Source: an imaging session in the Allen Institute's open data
# A small eye movement changes which somatostatin cells answer a picture

A mouse watches the same photograph flash again and again. Two inhibitory neurons in its visual cortex barely react. Then the eye flicks a few degrees to one side, and both respond. Ten seconds later, with that photograph back on the screen, it flicks the other way: one cell loses most of its response, and the other triples its resting brightness on flash after flash.

These are somatostatin (Sst) interneurons, often described as cells that pool the activity around them and return a broad blanket of inhibition. The ten recorded here were far more particular than that suggests. The most responsive depended on the picture, on where the eye pointed, on arousal, and on whether the picture had just been seen. One cell did nearly everything backwards. It was busier on a blank screen than during a film, and it stirred just before the mouse licked.

## The circuit and the experiment

From other work, Sst cells in the upper layers of primary visual cortex are excited mainly by nearby pyramidal neurons, through synapses that strengthen with repeated use. They inhibit pyramidal dendrites and help suppress responses to large stimuli. They are in turn inhibited by interneurons containing vasoactive intestinal peptide (VIP), which are active during arousal and running (reviewed by Yavorska and Wehr, 2016).

This Allen Institute session followed ten Sst-labelled cells in one adult male mouse, 275 micrometres deep in primary visual cortex, around the lower part of layer 2/3. The cells carried the calcium indicator GCaMP6f. Activity is given as the percentage rise in fluorescence, and a response is the rise that follows one flash. Responses began within about a tenth of a second of picture onset.

For an hour, one of eight natural pictures flashed for a quarter of a second every three quarters of a second. The mouse earned water by licking when the picture changed. It knew the pictures from 14 earlier sessions, but this was the first day on which flashes were occasionally left out. Five minutes of grey screen came before and after the task, and ten showings of a 30-second film ended the session.

The mouse sat still, moving the wheel during less than 4% of the task. For 35 minutes it licked impatiently, starting a bout roughly every five seconds, but it did see the changes. It answered 69 of 87, against about 29% of unchanged flashes at times when a change could have come. It then largely gave up, answering 11 of the remaining 146 changes.

Three cells, called A, B and C below, responded strongly to the pictures. A fourth, D, did so in rare bursts. Four more responded faintly to pictures, and all eight were driven vigorously by the film. The ninth is the contrary cell, and the tenth was too faint to characterise.

## Eye position shifts the response from one cell to another

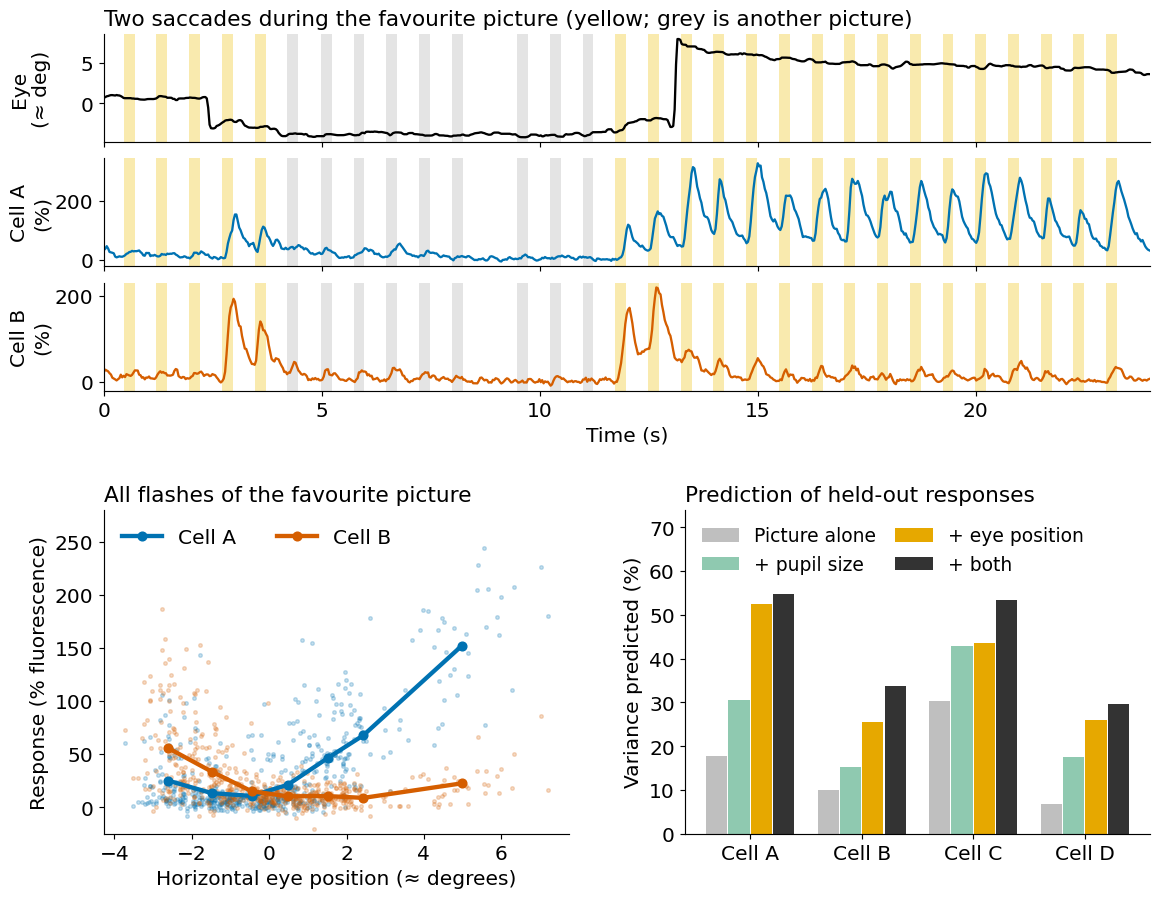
Five of the ten cells, including A to D, shared a favourite picture, yet their responses to it were erratic. Across 575 flashes of it, cell A gave about 1% or less on the weakest tenth and more than 97% on the strongest tenth.

Much of this apparent noise came from the eye. It drifted slowly and made 81 detected saccades during the hour, typically of about 5 degrees, and it spent nine tenths of the time within a horizontal span of about 7 degrees. (These angles are rough estimates from the size of the eye.) With the eye near its usual position, the favourite picture evoked 16% in cell A and 13% in cell B. With the eye more than about 2 degrees to one side, A gave 111% and B 16%. With the eye displaced to the other side, A gave 25% and B 55%.

Picture identity alone predicted 16% of the flash-to-flash variance in cells A to D, on stretches of the session held out for testing. Picture and eye position together predicted 37%, and in cell A the figure rose from 18% to 52%. In each of the four, the true eye record beat all 300 time-shifted copies. Most of the gain came from the favourite picture; for the other seven, the figure rose only from 8% to 11%. The effect was immediate. Across 64 saccades made while one picture kept repeating, each cell's response jumped roughly as its behaviour at those eye positions at other times predicted, with correlations of 0.46 to 0.83. Eye position added less in the other six cells.

Saccades tend to come with arousal and body movement, but a general surge would not push two cells in opposite directions. With the mouse still, not licking, and at least five seconds past a saccade, eye position still raised the predicted variance from 15% to 28%. Movement of the brain explained little. Subtracting all of the neuropil, the glow of labelled processes around each cell, left the result intact. Cell C is the doubtful case: it responded more with the eye displaced either way, and pupil size predicted it as well as eye position did.

The probable mechanism is simple. An eye movement slides the picture across the retina and brings different features onto the pyramidal cells that feed each interneuron. Mouse visual cortex is also known to receive a non-visual saccade signal (Miura and Scanziani, 2022), but that signal is brief, whereas this effect lasted for seconds and depended on the picture. Receptive fields were not mapped, so the retinal explanation remains an inference. If it is right, these Sst cells sample their surroundings selectively enough that a few degrees matter.

## Preferences shift with gaze, and some responses fade

The pictures were far from equal. Averaged over the eight film-driven cells, the best evoked 15% and the worst less than 1%. Seven of the ten cells kept the same favourite in both halves of the task, and the ten profiles across pictures correlated between halves at a median of 0.87, with a range of 0.55 to 0.97.

Cells A, B and D were among the four least stable, and two of them changed their ranking with the eye. In the clearest examples, with gaze to one side, cell D preferred the shared favourite to a rival picture by 33% to 5%. With gaze to the other side, the rival won by 8% to 3%. Cell B reversed in the opposite direction with a different rival, going from 55% against 20% to 16% against 25%.

Some of what looks like drifting preference may thus be a fixed cell in a mouse whose gaze and arousal have changed. Cell D's response to the favourite tripled between halves, and eye position and pupil size together accounted for most of the increase.

That is not the whole story. Cell B's response to one picture fell from 23% to 2% between halves, and fell as far with the eye at its usual position, while its response to the favourite barely changed. Cell A's response to another picture fell from 21% to 4%. A loss of focus would have dimmed responses to all pictures. Slow adaptation of particular inputs is one possible cause.

## Arousal doubles the response

For the same picture at the same eye position, cells A to D responded 1.8 to 2.3 times as strongly when the pupil was in its widest third as in its narrowest third, after allowing for its slow widening over the hour. The difference in diameter was about 29%. Seven of the eight film-driven cells showed a reliable increase. In A to D it was still 1.6 to 1.9 times when the mouse was neither moving nor licking. Pupil size and eye position together brought the predicted variance in those cells to 43%.

Arousal did little without a stimulus. On the grey screen, seven of the eight cells differed by less than 1% in fluorescence between wide and narrow pupils. Arousal therefore seemed to act mainly as an amplifier of visual drive.

This is the opposite of what the simplest circuit scheme predicts, in which arousal recruits VIP cells and so silences Sst cells. It agrees with the finding that running increases Sst responses to large stimuli (Dipoppa and colleagues, 2018), and shows a similar effect in a sitting animal. Stronger pyramidal input probably outweighs any added VIP inhibition. Direct excitation by acetylcholine, or more light entering a wider pupil, could contribute.

The eight cells averaged 5.2% per flash while the mouse was working for water and 4.8% after it gave up, but this similarity hides a decline. The later pupil was 11% wider, and the picture changed twice as often once premature licks stopped delaying it. At matched pupil size, or at the same number of flashes after a change, the later responses were about a third smaller. Much of the fall came in the first quarter of an hour, so time may explain it as well as lost motivation does. Early responses to a change did not distinguish the 69 hits from the 18 misses of the working period, though so few misses make this a weak test.

## A film wakes cells that the pictures barely reach

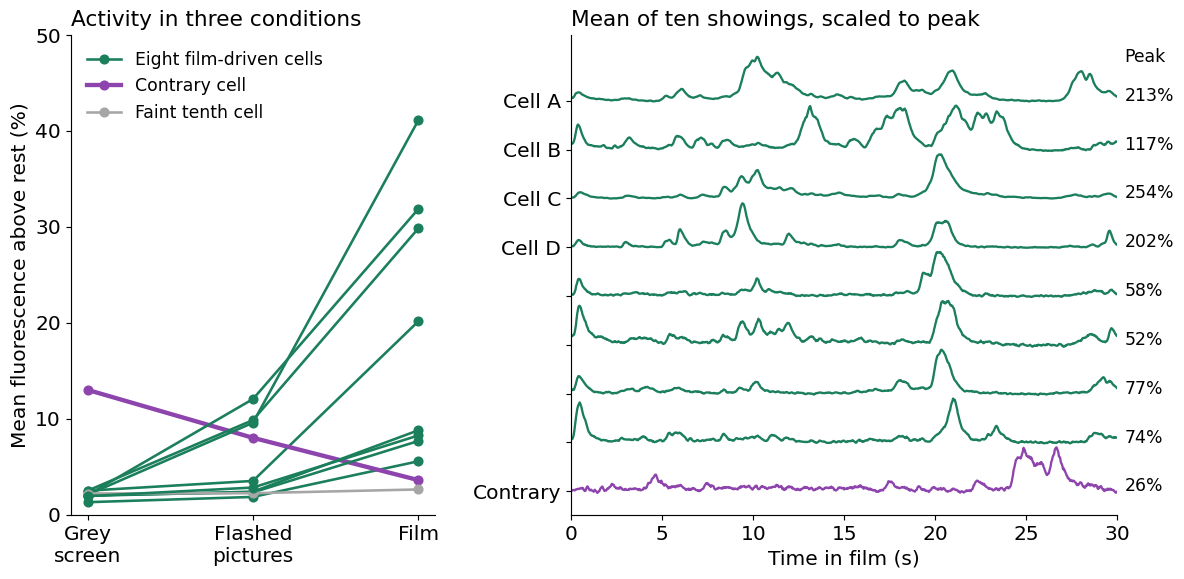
On the grey screen, eight cells showed almost no calcium transients. Seven of them essentially never rose 20% above rest, and the eighth did so for less than 1% of the time. Their mean level was 2% on grey, which is about the noise floor, 5.6% during the task and 19% during the film. The gap between task and film remained at matched pupil size with the mouse still, at 5.8% against 20%.

Each cell's best moment in the film exceeded its average for its best picture by a median of 6.5 times. The four cells that reached only 5 to 7% for their best picture reached 52 to 77% in the film. Judged on the task alone, they would have seemed nearly unresponsive. Film responses were repeatable, with correlations of 0.84 to 0.98 between odd and even showings.

All eight cells peaked together about 20 to 21 seconds into the film, and for six this was their largest response. At other moments the stronger cells went their own ways. The population thus seems to have both a shared mode and private ones.

One possible reason for the film's strength is that sustained, moving input keeps pyramidal cells firing long enough for their synapses onto Sst cells to strengthen, whereas a brief flash does not. The film also offered many more scenes, was less familiar and came last, so motion cannot be singled out as the cause.

## The strong cells respond more to the second flash

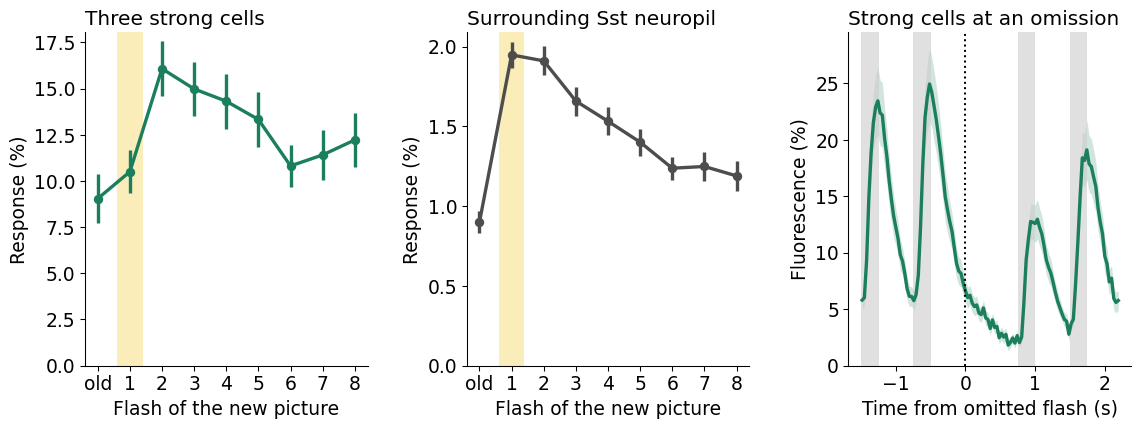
A change detector should respond most to the first flash of a new picture. Cells A, B and C peaked one flash later. Over 225 changes, their mean response was 10.5% to the first flash and 16.1% to the second, a ratio of 1.53 (95% interval 1.35 to 1.76). It fell back to about 11% by the sixth. The peak came too late to guide the lick, which typically followed the change by 0.4 seconds.

Reward and arousal explain part of this. The ratio was 1.8 after rewarded changes, but it was still 1.36 after 129 changes with no lick and no pupil dilation. With wheel movements and saccades also excluded it was 1.28, and only cell C showed the effect reliably on its own.

Omissions gave a complementary result. A pause should let an adapted cell recover. Instead, the flash after an omission evoked 37% less than the flash before it, 9.1% against 14.5%, whether or not the mouse licked. These cells seem to be primed by a recent flash of the same picture, and to lose that priming when the gap lengthens from half a second to a second and a quarter.

Strengthening of their excitatory synapses would fit, as would inhibition from VIP cells building during the gap. The indicator is a rival explanation, because leftover calcium can make the next burst look brighter. The surrounding neuropil shared the drop after an omission, falling by 39%, but not the second-flash peak. It more than doubled its response on the first flash of a new picture and grew no further on the second. The boost was also brief: eight or nine seconds after a change, all three cells responded about a quarter less than over the first three flashes. In other work, about two thirds of Sst cells likewise weaken over ten seconds of stimulation (Heintz and colleagues, 2022).

## One cell fills the gaps

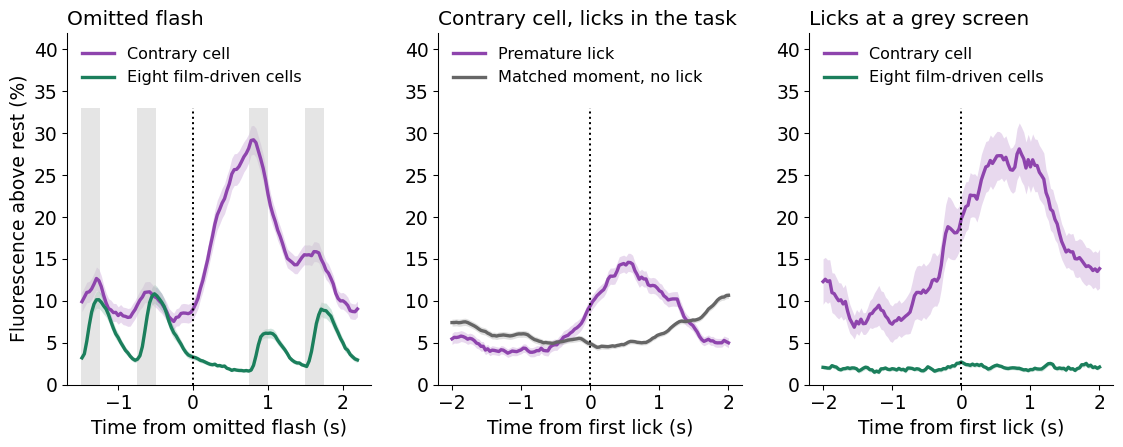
The contrary cell ranked the three conditions in reverse, averaging 13% on grey, 8% during the task and under 4% during the film. On the grey screen it spent 24% of the time more than 20% above rest.

When a flash was omitted, it climbed from about 8% to 30%, and it turned downward within about a tenth of a second of the next picture. It rose by more than ten points on half of the 184 omissions, compared with 8% of ordinary flashes. No other cell rose by even one point on average. The climb survived neuropil subtraction and occurred without licking. It appeared within the first few omissions this mouse had ever seen, and was about as large after the animal gave up as before.

It need not signal a broken expectation. A cell that is active on grey and suppressed by most pictures could rebound whenever the grey lasts longer, although this one overshot to twice its usual grey level. Electrical recordings in this task have found that omission activity in visual cortex continues a ramp begun after the previous picture (Nitzan and Buzsáki, 2025).

The profile closely resembles that of VIP cells viewing familiar pictures (Garrett and colleagues, 2020), which is surprising in a cell labelled as Sst. One guess is that other Sst cells inhibit it. The picture that drove the others least actually excited it, holding it at 21%, above its grey level, against 2 to 9% for the remaining pictures. Against that guess, its flash-to-flash fluctuations were almost unrelated to theirs. It may be an unusual Sst subtype, or not an Sst cell at all. This mouse line labels some other interneurons, including parvalbumin cells that make up about 2 to 3% of labelled neurons in layer 2/3 of visual cortex (Hu and colleagues, 2013).

## The same cell stirs just before a lick

Before 269 premature licks, the contrary cell rose by 2.8 points, starting from a slight dip. At moments without a lick, matched for picture, flash timing and time since the last lick, it fell by 0.6. The rise was detectable about 0.4 seconds before the tongue touched the spout, ahead of the small brain movement that accompanied licking. It also appeared before 47 bouts on the opening grey screen, where no picture could have caused it. There the cell went from a dip of 8% to 17% before the first lick, while the eight film-driven cells stayed nearly flat. That rise came mostly from a quarter of the bouts and began together with the brain movement, so the mouse may already have been moving.

This does not look like a motor command. The rise told a coming lick from a matched moment only 59% of the time, where chance is 50%. It was not reliable before rewarded licks, and most of the activity came after licking began. Cell B also responded somewhat more just before premature licks, but only when pictures were present.

The contrary cell tracked how fast the pupil was widening, with correlations of 0.23 to 0.45 in four separate parts of the session, including those with almost no licking. Rapid dilations are known to accompany bursts in the noradrenaline fibres that reach the cortex (Reimer and colleagues, 2016). A plausible guess is that brief surges of arousal both excite this cell and prompt the mouse to try a lick.

## What this suggests

Ten cells in one mouse cannot say how common any of these behaviours is, and calcium imaging can miss steady, low-rate firing. They do show that one genetic label, in one small patch of cortex, covered two opposed kinds of activity. Most cells needed visual input and were amplified by arousal. One was held down by most visual input and followed arousal even on a blank screen. Among the strongly driven cells, repeating a picture did not repeat the response. If their calcium reflects their output, a small eye movement can redistribute the inhibition reaching nearby dendrites.

